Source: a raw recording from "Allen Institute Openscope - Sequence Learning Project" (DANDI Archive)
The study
Head-fixed mice on a running wheel passively watch three 2 s greyscale natural movie clips (A, B, C) while a multi-plane two-photon microscope images four visual cortical areas at two depths each. Random-order sessions come before and after training sessions in fixed A-B-C order. The study asks whether cortical neurons come to predict a learned sequence, and whether several areas do so.

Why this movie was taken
It is one excerpt of many, not chosen for its content, from a training session (repeats 220-230 of 500, 22 min in, 2 earlier training sessions). Awake female mouse 677038 (113 days, Cux2-CreERT2;Camk2a-tTA;Ai93) expresses GCaMP6f in upper-layer excitatory neurons, which brightens when a cell fires. Primary visual cortex, 265 µm deep. Left: fluorescence. Right: the same field as dF/F against each pixel's median in this clip, 0 to +59%, so constant brightness does not show. 142 frames over 59.26 s (about 0.42 s apart), each averaging 4 raw frames; 1.14 µm pixels; smoothed, authors' motion correction; speckle is noise. Clips run back to back: A starts at 2.8 s and every 6 s after, B at 4.8 s, C at 6.8 s and likewise. Running is mainly about 33-48 s, with slow movement about 6-12 s.

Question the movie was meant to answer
Which cells change brightness, when, and is there any relation to clip, sequence position or running?

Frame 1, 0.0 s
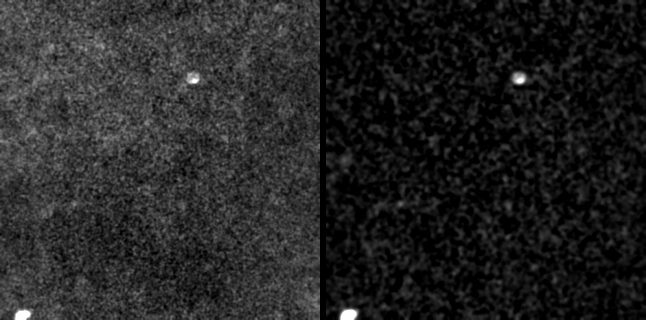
This is a thin optical slice through the upper layers of primary visual cortex in an awake mouse, probably around deep layer 2/3. The excitatory pyramidal neurons here receive input from layer 4, from neighbouring pyramidal cells and from higher visual areas, while unlabelled interneurons hold their firing down. When a neuron spikes, calcium enters through voltage-gated channels and binds GCaMP6f, which brightens within tens to hundreds of milliseconds and fades over roughly a second or less, longer after a burst. Each flash therefore reports recent firing, blurred in time. The experiment asks whether these cells follow the image content of A, B and C, come to anticipate a learned order, or change with running, which in other V1 recordings often raises responsiveness.

By the stated timing, clip B has been on for about 1.2 s and the mouse is not in a listed running period. Activity is sparse: two somata, one in the upper middle of the field and a brighter one at the lower left corner, stand well above their own medians, so both have probably fired within the last second or so. The remaining tissue shows only dim neuropil and noise, as expected if most neurons are near silent. One frame cannot tie either cell to clip B.

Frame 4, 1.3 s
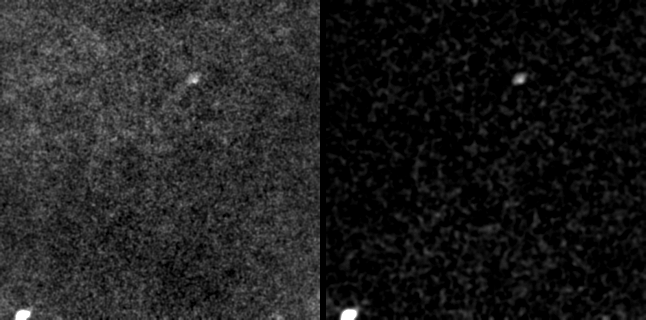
The upper-middle neuron probably fired again late in clip B and then fell quiet or slowed. Its soma brightens from 0.0 to 0.4 s, is still strong at 0.8 s as B gives way to C, and is clearly dimmer by 1.3 s, about half a second into C. A quick rise and slower fall is what GCaMP6f gives when spikes let calcium in, and pumps and buffers then clear it. Image content late in B could have driven the firing, but so could spontaneous or recurrent input; only later repeats can separate these.

The corner neuron behaves differently: it stays at the top of the display range throughout, across the B-to-C change. Since GCaMP6f usually fades within about a second, it has probably kept firing, though a very large earlier burst could also outlast this interval, and clipping hides any modulation. No other soma rises convincingly above noise, so the C onset has not recruited a visible population here.

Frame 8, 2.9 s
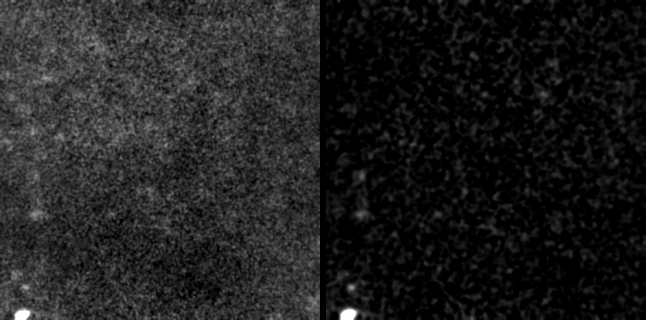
A second neuron, in the lower left-centre of the field, fires briefly about 0.9 s into clip C: its soma appears at 1.7 s, is nearly gone at 2.1 s and absent at 2.5 s. So short a transient suggests one or a few spikes rather than a sustained burst. The upper-middle neuron keeps dimming and is lost in noise by 2.1 s, which supports calcium clearance after its firing stopped. The corner neuron stays at the display ceiling into A, through the rest of C, making prolonged firing likelier than one decaying burst, although a cell that stays abnormally calcium-loaded is possible.

Background dF/F dips across the whole field at 2.5 s and jumps back by 2.9 s, as A begins. The jump is about as large in the darkest tissue as in the brightest, so light from the screen reaching the detector is a likelier cause than neuropil activity or a shift in depth, which should scale with or redistribute the fluorescence. Several faint spots then stand out along the left side. Because A began only 0.1 s earlier and the raised background lifts them all, they are poor evidence for an A response; weak firing before A could explain them.

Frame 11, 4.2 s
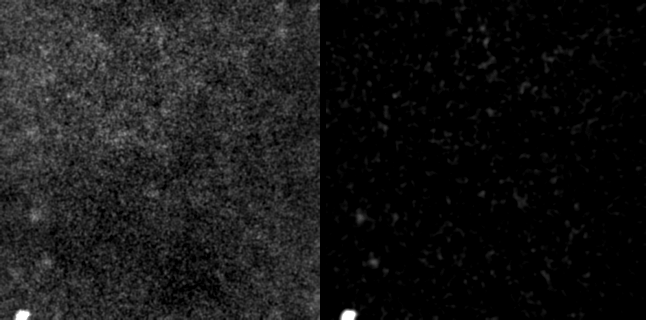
Two neurons on the left side of the field fire weakly and one after the other during clip A, which fits sparse coding with different cells active at different moments of the clip. The first, already faint at 2.9 s, peaks around 3.4 s, stays visible at 3.8 s with a hint of the dim centre expected where GCaMP6f is kept out of the nucleus, and is fading by 4.2 s. The second, below it, appears only at 3.8 s, about 1 s into A, and weakens by the next frame. Each probably fired a few spikes, driven by a passing image feature or by spontaneous input.

The first cell's persistence in one place makes movement a poor explanation for that spot, though averaging leaves its onset relative to A uncertain. The other faint spots fade by 3.8 s, the field-wide background drops again, and the corner neuron remains saturated, showing no visible relation to clip so far.

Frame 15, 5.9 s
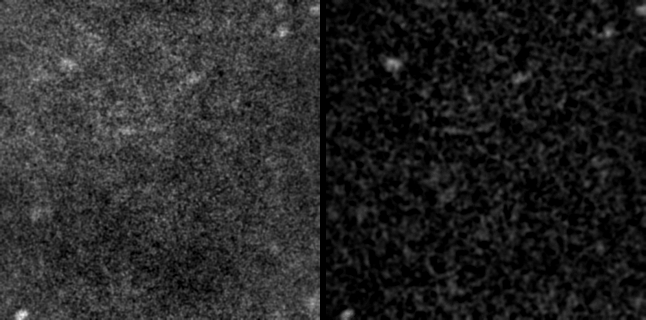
More neurons fire as clip A gives way to B, still one or a few at a time. Two upper-field cells flash at 4.6 s, in the frame that ends around B's onset, and the stronger fades by 5.0 s, so B is an unlikely trigger. By 5.5 s, about 0.7 s into B, an upper-left neuron, a central neuron and one at the top right corner are bright, and the left-side neuron from clip A brightens again. The upper-left cell stays bright at 5.9 s. The upper-middle neuron of the first frames reappears faintly then, at the same place to within about 1 µm and at nearly the same phase of B, so it is probably the same cell firing weakly.

The corner neuron finally drops below the display ceiling, probably clearing calcium after its firing slowed. Background rises across the field at 5.5 s, nearly as much in dark as in bright tissue. That evenness fits light from clip B leaking into the detector better than neuropil activity or arousal, though a smaller neuropil part is possible. Brief image motion may also occur: the central soma smears into a thin streak by 5.9 s.

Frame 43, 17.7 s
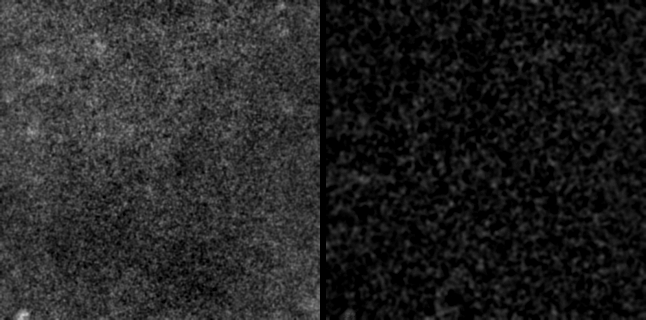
The patch becomes busy from about 6 to 11 s, while the mouse moves slowly, and then falls almost silent. The upper-middle neuron fires strongly at 7.6 s, 0.8 s into C, and fades until about 10 s. It also fired around B and C one cycle earlier, but is silent in the next two Bs and the C between them, so the link is unreliable. A cell near the top edge saturates at 8.4-9.2 s, across the C-to-A change. The left-side neuron that fired in the first A fires again at 8.8 s, and an upper-right cell bursts late in A, peaking near B onset at 10.9 s. From 12 s, few somata other than the corner neuron rise clearly. Slow movement or arousal may have raised excitability, but one bout cannot show it.

Another neuron, near the upper right corner, fires at 8.4-9.2 s and more weakly at 14.7-15.1 s, both around the change from C to A. It was silent at the A onset at 2.8 s and also fired in B near 6 s, so this is only a hypothesis.

The corner neuron dims from 5.5 s, returns to the ceiling at 8.8 s as A begins, stays there through B and C into the next A, and then dims from 16.0 s to near baseline by 17.7 s, outlasting both clips and movement. Background is raised at the same phase of B at 5.9, 11.8 and 17.7 s, as clip-locked screen light would be.

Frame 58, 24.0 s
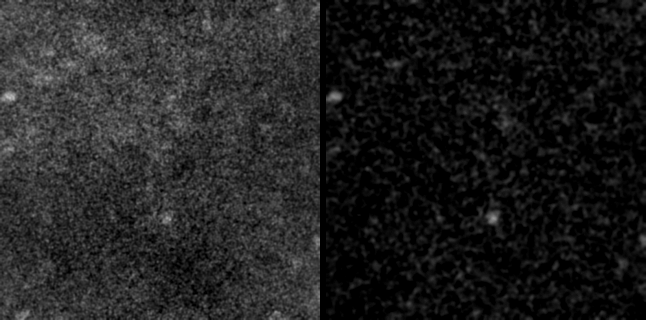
The corner neuron, quiet late in clip B at 18.5 s, fires a new burst in clip C. Its soma starts to brighten at 19.3 s, is at the display ceiling at 19.8 s, about 1 s into C, dims by 20.6 s, brightens again at 21.0 s just after A begins, and is nearly at baseline by 21.9 s. In earlier cycles it was already bright or only briefly active during C, so a C link is at most a hypothesis, and two pulses across C and A fit a burst that ignores clip borders.

A left-edge neuron fires strongly around the change from A to B: silent at 22.3 s, saturated at 22.7 s and fading by 24.0 s. Because each frame averages about 0.4 s and B starts at 22.8 s, late-A content, anticipation of B, B's onset or spontaneous input could each drive it, and one event cannot separate them.

A right-edge cell and a second left-edge cell flash at 23.5 s, 0.7 s into B, and the right-edge cell fades by 24.0 s as a lower-central cell appears. The upper-middle neuron active at this phase at 0.0 s is silent. The active cells keep changing between repeats, with no listed running. Background again peaks across the field at 23.5 s, the same phase of B as before.

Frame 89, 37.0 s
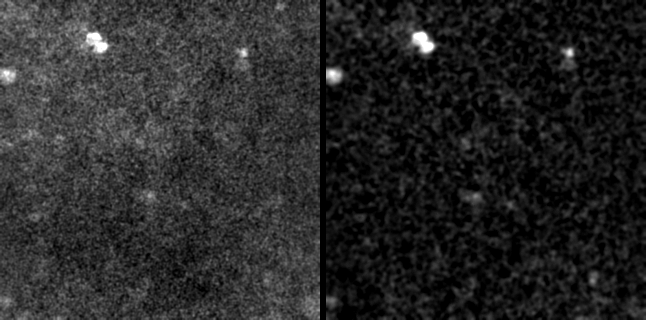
As the mouse runs, a few neurons fire strongly around the B-to-C change, slightly staggered. The lower of two touching upper-left somata is already at the display ceiling at 36.6 s, when a left-edge cell also begins to brighten; by 37.0 s, 0.2 s into C, the upper soma has joined it. None stood out at 36.1 s. The first two therefore began firing late in B or at the change itself, and averaging over about 0.4 s cannot separate these. Nearby cells may share an input, but one event cannot show that. Their different onsets argue against image motion doubling one cell into two.

An upper-right pair, one soma brighter than the other, flashed at 34.9 s, 0.1 s into B, faded by 36.1 s and is lit again, so it follows no single clip. A lower-left-centre cell fired from late A into B. Earlier, before running, the neuron near the upper right corner fired at 26.9-27.3 s as C gave way to A, its third burst at that change, but it missed those at 20.8 and 32.8 s. A left-side cell fired from 26.9 s and peaked at 28.6 s.

The corner neuron stayed silent through this whole interval, including both Cs, which weakens its C link. Running may raise excitability, but activity stayed sparse from 33 to 36 s.

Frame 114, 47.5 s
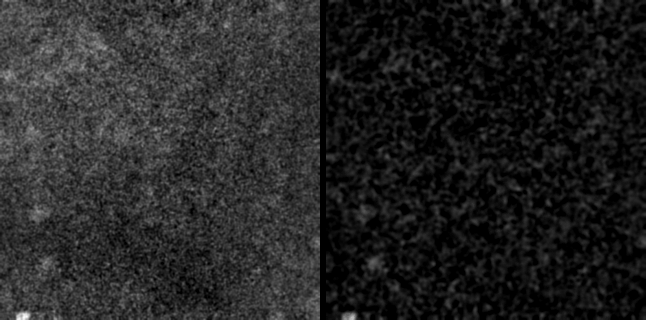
During running, this patch still fires in scattered, brief bursts, and most cells are active when the mouse runs fastest. About eleven somata rise clearly in each of the fastest stretches (36-39 s and 42-45 s), against about eight and five in the slower ones after each. Late in C, at 38.2 s, a left-side neuron saturates and a central one brightens; two cells below the left one stay bright into A. A left-side neuron with a dim centre, probably its GCaMP-poor nucleus, is bright 0.8 s into B at 41.6 s. By 42.4 s it has faded, while another left-side neuron below it saturates and a lower-left cell, already rising at 41.2 s, peaks. The upper-left pair that burst near this B-to-C change at 37.0 s shows only faint signal here. The left-edge cell flares from late C into A, strongest at 45.0 s.

The corner neuron bursts at 39.1 s, 0.3 s into A, and clears from 40.8 s, then bursts again at 47.1-47.5 s early in B. With its earlier burst in C, this leaves no fixed clip phase.

Background sinks to a low late in A, at 46.3-46.7 s, then recovers by 47.5 s in B. The same swing accompanies other A-to-B changes and is nearly even across dark and bright tissue, so screen light explains it better than neuropil, movement or blood volume. It says little about running.

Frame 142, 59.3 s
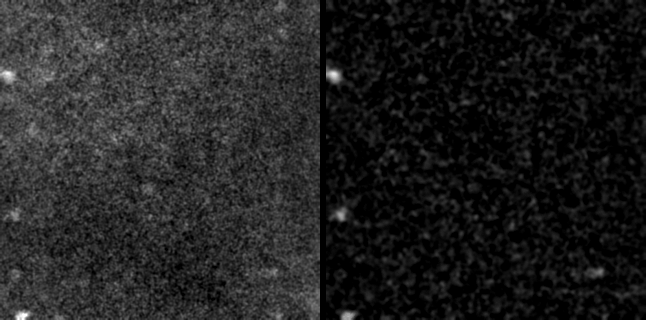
After the listed running ends, neurons still fire in brief, scattered bursts, so running is not needed for strong responses here. Late in B and early in C, at 48.3-49.6 s, an upper-left cell and two right-side cells are bright. A central neuron saturates at 50.9 s, as A begins, and fades within a second. The same neuron bursts again one cycle later but at another moment: absent from dF/F at 55.5 s, at the display ceiling at 56.3 s (1.5 s into C), dimmer at 57.2 s and nearly gone by 58.0 s, as expected when calcium clears. Two strong bursts at different phases argue against simple clip tuning. Late in B at 54.2 s a left-central cell and two right-side cells light up modestly.

The corner neuron stays quiet from 48.8 s until it brightens at 56.7 s and saturates by 57.2 s, just after A begins, and it is still bright in B. It also rose at the A onsets near 8.8 and 39.1 s, but not at most others, and it burst in B and C too, so it has no dependable phase. Two left-edge cells, silent at 58.4 s, are bright 0.5 s into B, but neither stood out at 53.4 s, at a similar phase.

With so few repeats, no cell here shows a dependable link to clip, sequence position or running, though weak or infrequent tuning could be missed.

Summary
Upper-layer pyramidal neurons of V1 receive input from layer 4, neighbouring cells and higher areas, while inhibition keeps most of them near silent. When one spikes, calcium enters and GCaMP6f brightens, then fades as the calcium is cleared. Here a few scattered cells fired at a time. The upper-middle neuron was active at 0-2 s, weakly near 6 s and strongly from 7.6 s, all at one place, then stayed silent after about 11 s. The corner neuron was bright for long stretches before about 16 s, and later in separate bursts (19.8, 39.1-40.3, 47.5 and 57-59 s). Two touching upper-left cells and a left-edge cell fired, slightly staggered, at 36.6-37.0 s, during running. A central cell burst at 50.9 and 56.3 s, after running. Background rose across the whole field in every B, peaking about 0.5-1 s after onset, with smaller peaks early in C and A and a low late in A.

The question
Partly answered. No single cell followed a clip dependably. The best candidate, a neuron near the upper right corner, fired around the C-to-A change in three of ten cycles (8.8, 14.8 and 26.8 s) and also at other times. About ten of 63 active sites repeated their timing a little more than chance, mostly from two or three bursts each, so weak tuning is possible. Sparse, stochastic firing at fixed moments is usual for V1 during natural movies (PMC8397750). The background did follow the clips, but probably not through neurons (below). More cells were active while running (about 2.5 somata at a time, against 1.2 with no listed movement), most in the fastest stretches. This is suggestive only, with one bout and near silence at 12-20 s; in other V1 recordings cells change in both directions with running (PMC8967903). Learning or prediction cannot be judged without following these cells into the random-order sessions.

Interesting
1. The background wave repeats with each clip. In an earlier random-order recording of the same mouse, B raises it after every predecessor, including grey, and it is flat on grey, so it follows B's content and needs no learned order. Nearly the same waveform appears in PM and AM of other mice, and here it is almost as large in dark as in bright tissue. Light from the screen reaching the detector is therefore the likeliest cause (fairly sure); a smaller neuropil part remains possible, since V1 neuropil does respond reliably to visual stimuli (PMC5519560). Test: compare with clip luminance, and record with the laser shuttered.

2. The upper-middle neuron responds in two cycles and then drops out. This could reflect adaptation, arousal (the second bout fell in slow movement) or slow axial drift; no sideways drift was found. The silence is clear; the cause is not. Test: follow it across repeats with pupil, running and depth estimates.

3. The corner neuron's activity outlasts individual clips. Three of its rises came as A began (8.8, 39.1 and 56.7 s), but others came in B and C and most A onsets brought none. It may be a highly active cell or an abnormally calcium-loaded one; its later clearance to baseline between bursts favours bursting. Test: inspect unclipped traces and nuclear filling across sessions, and make a targeted electrical recording in a similar cell.

